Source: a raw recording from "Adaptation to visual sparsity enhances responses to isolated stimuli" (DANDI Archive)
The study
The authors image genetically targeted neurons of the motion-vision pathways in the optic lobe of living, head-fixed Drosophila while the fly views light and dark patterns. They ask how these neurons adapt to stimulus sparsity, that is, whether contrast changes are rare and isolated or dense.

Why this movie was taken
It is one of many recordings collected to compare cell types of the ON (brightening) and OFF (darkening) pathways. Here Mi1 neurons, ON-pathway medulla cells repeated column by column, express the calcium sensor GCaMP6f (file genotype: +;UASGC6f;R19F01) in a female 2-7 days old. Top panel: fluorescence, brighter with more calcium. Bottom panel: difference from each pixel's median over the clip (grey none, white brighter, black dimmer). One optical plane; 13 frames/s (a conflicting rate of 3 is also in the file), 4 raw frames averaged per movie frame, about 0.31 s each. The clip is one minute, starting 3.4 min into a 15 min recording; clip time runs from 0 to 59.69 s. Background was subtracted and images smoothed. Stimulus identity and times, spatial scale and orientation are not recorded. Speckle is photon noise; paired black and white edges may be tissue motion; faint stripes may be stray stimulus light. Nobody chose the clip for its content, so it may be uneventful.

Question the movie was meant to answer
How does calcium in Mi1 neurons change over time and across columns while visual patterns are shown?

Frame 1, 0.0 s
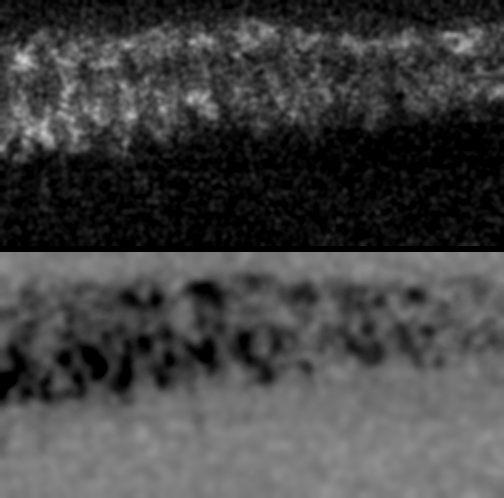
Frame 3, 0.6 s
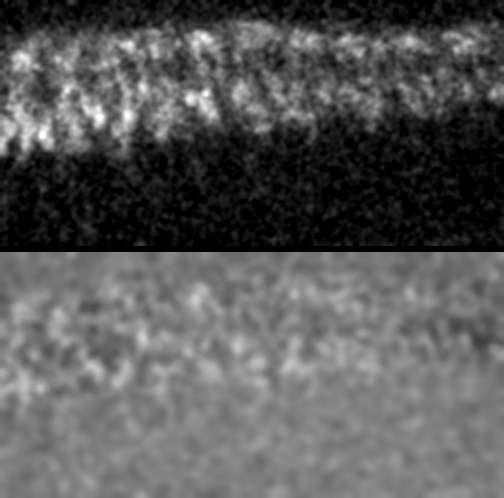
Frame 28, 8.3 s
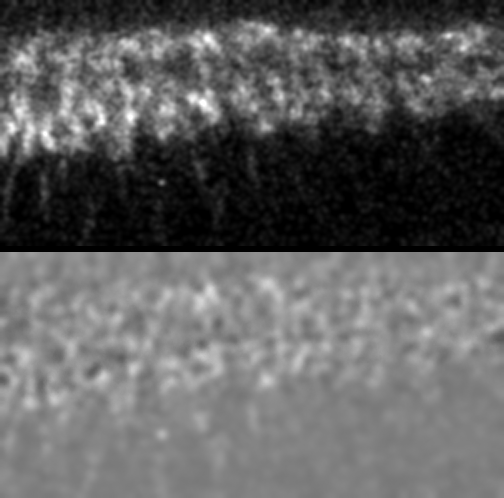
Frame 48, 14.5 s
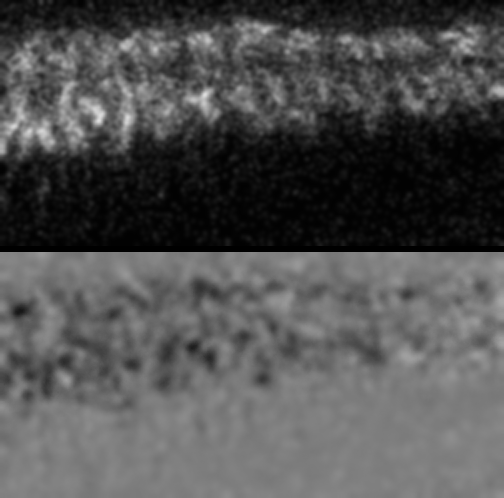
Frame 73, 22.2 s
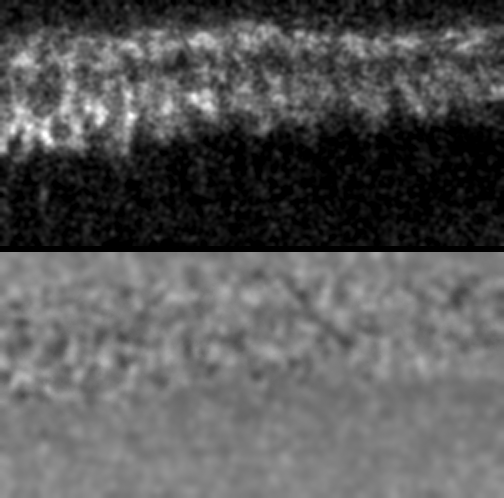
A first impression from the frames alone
The sequence of shared troughs may repeat about every 30 s. Seen: by the notes' measurements, deep troughs fall at 0.0, 29.8 and 59.7 s. The first two recover in similar steps: about 36-37% low, then about 19%, then median within 0.6-1.0 s. Each is followed by a small dip that is worst at the thin end (1.2-1.5 s and 31.4 s). Other troughs pair roughly at the same offset: 14.8 with 45.5, 20.6-21.8 with 50.8-52.3, and 25.5 with 55.1 s. Against this, the dips at 32.3, 33.2 and 39.1 s have no clear partner 30 s earlier, 27.4 s pairs only with a slight sag at 57.2-57.5 s, and the stripe onsets are 32.3 s apart. Inference: the fly may be seeing a partly repeating stimulus. That would make the irregular troughs stimulus-locked and the unmatched dips state or movement. The clip holds barely two cycles and the pairs were found after looking, so coincidence is quite possible.

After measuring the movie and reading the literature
No reliable 30-second repeat in Mi1 dimming
Fly Mi1 neurons dim together several times in this minute, but the apparent 30-second repeat is no better than chance; two of the deepest dips instead fall in the only two spells, 32 seconds apart, when faint stripes that are probably stray display light mark the picture.

Mi1 cells carry brightening signals column by column. The first reader thought that their shared troughs repeat about every 30 s. The test that would settle this, the full 15 min with a stimulus log, cannot be run here.

The troughs are real. There are 14 in the minute, and activity common to all columns explains 92% of the variance over twelve bins. In-plane shifts are a fraction of a pixel and the tissue pattern is largely kept, as a common fall in calcium would give, although a small focus change is not excluded.

The quoted times hold too: deep troughs at 0.0, 29.85 and 59.7 s, the first two recovering alike for two steps. As evidence for a cycle this is weak. The largest autocorrelation between 20 and 40 s is 0.46, at 32.0 s, and surrogates reach it in 8-10% of runs. The 29.8 s value drops from 0.42 to 0.12 when nine frames at the ends are removed. Finer column patterns do not recur at 30 s. None of 5 other movies peaks near 30 s, yet the same test finds a clear 12 s cycle in a Tm2 movie. Power is limited: a repeat carrying half the variance is missed half of the time, and a broad hump near 31 s survives trimming.

A clue lies in the background. Horizontal stripes with coherent, advancing phase fill frames 84-90 and return about 32.2 s later, lasting to the end. I infer stray display light beating with the scan. In 2 of 2 spells the signal falls, to -35% and -46%; 1 of 84 placements with the same spacing does as well, the true one, and 2 of 195 circular ones. The final trough then pairs with 27.4 s rather than 29.85 s. Against this, the link was found after looking, rests on two spells in one fly, covers 3 of 14 troughs, and the mean level in the spells is only ninth lowest of 105. No other movie shows stripes, so it is untested elsewhere.

Processing is an unlikely cause of the falls. Background subtraction leaves the dark zone within 1 unit, against a band mean of 363, and the 29.85 s trough has no stripes. Four-frame averaging limits timing to 0.31 s. Excerpting matters most: a one-minute cut puts two of the three key troughs at its ends.

So the falls are seen; their cause is not tested. The nearest paper opened, PMC13211874, shows Mi1 responses to full-field flashes. The source paper was not available. The 30 s repeat is probably coincidence, and any stimulus locking is what visual neurons are expected to show.

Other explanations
A. Exact or near-exact 30 s stimulus cycle: about 5%. For: 29.85 s between deep troughs, matching first two recovery steps, thin-end dips after both. Against: stripes recur at about 32.2 s and are absent near 55 s; the ends drive the lag value.
B. A cycle of about 32 s with only some events repeated: about 20%; it overlaps part 2 of the best explanation. For: stripe onsets, and the fall in 2 of 2 spells. Against: column residuals at 32.0-32.3 s r 0.00-0.02, trimmed r 0.05-0.15, pairing at 32.0 s 4 of 13, only two onsets.
C. Behavioural state, movement or focus drives the stripe-time falls: about 20%, more for the other troughs. For: shared by all columns, larger residuals at the thin end, weak correlation with shift, no behaviour recorded. Against: small shifts, pattern kept, falls coincide with stripes.
D. Background subtraction makes the stripe-time falls: about 5%. For: the dimmest tenth of each frame is subtracted, and stripes alter it; intercepts are -18 and -34 units there. Against: after subtraction the dark zone differs by 1 unit between stripe and other frames (6.7 against 7.6), the band mean is 363, the falls scale with tissue brightness (slopes 0.72 and 0.65), and the equally deep 29.85 s trough has no stripes.

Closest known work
Nearest: PMC13211874 (opened): GCaMP6f imaging of Mi1 under full-field flashes. Same: cell type, indicator, whole-field responses. Differs: known stimulus; no trough sequence or 30 s cycle in the passages read. PMC8371135 (opened): 2 s full-field flashes with 4 s interleave, ternary noise, DLP projector, stimulus timestamps; similar display and imaging, OFF-pathway cells. PMC7515906 (opened): stimulus light within the detection range makes an image artefact; the same cause as proposed for the stripes, not used as a stimulus clock in the passages read. Left as new: nothing biological; only the use of stripes to time two troughs in one movie.

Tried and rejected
Autocorrelation of the trace, of ranks (0.29 at 29.8 s, maximum 0.43 at 30.8 s) and of three column groups (maxima 0.43-0.47 at 30.2-32.0 s), with ends trimmed, and with 25.8-31.1 s left out (r 0.15-0.27 at 29.8-32.3 s); trough pairing against shuffled intervals; windowed lag correlations, which change sign along the clip; best match of the final 8 s, 38 s earlier (r 0.62), not 30 s; residual column patterns (best 20-40 s lag 33.5 s, r 0.16, unpredicted, one of 67 lags). Stripe measure by row-profile SD in other movies follows tissue brightness, so a spectral search in a dark block replaced it and found no stripe spell. Averaged row profiles of the two spells do not correlate (-0.29), as a drifting phase predicts. The earlier P of 0.0007 for random window pairs ignores overlap of windows and is replaced by the spacing-preserving and circular tests. One script failed on a library argument and was rewritten.

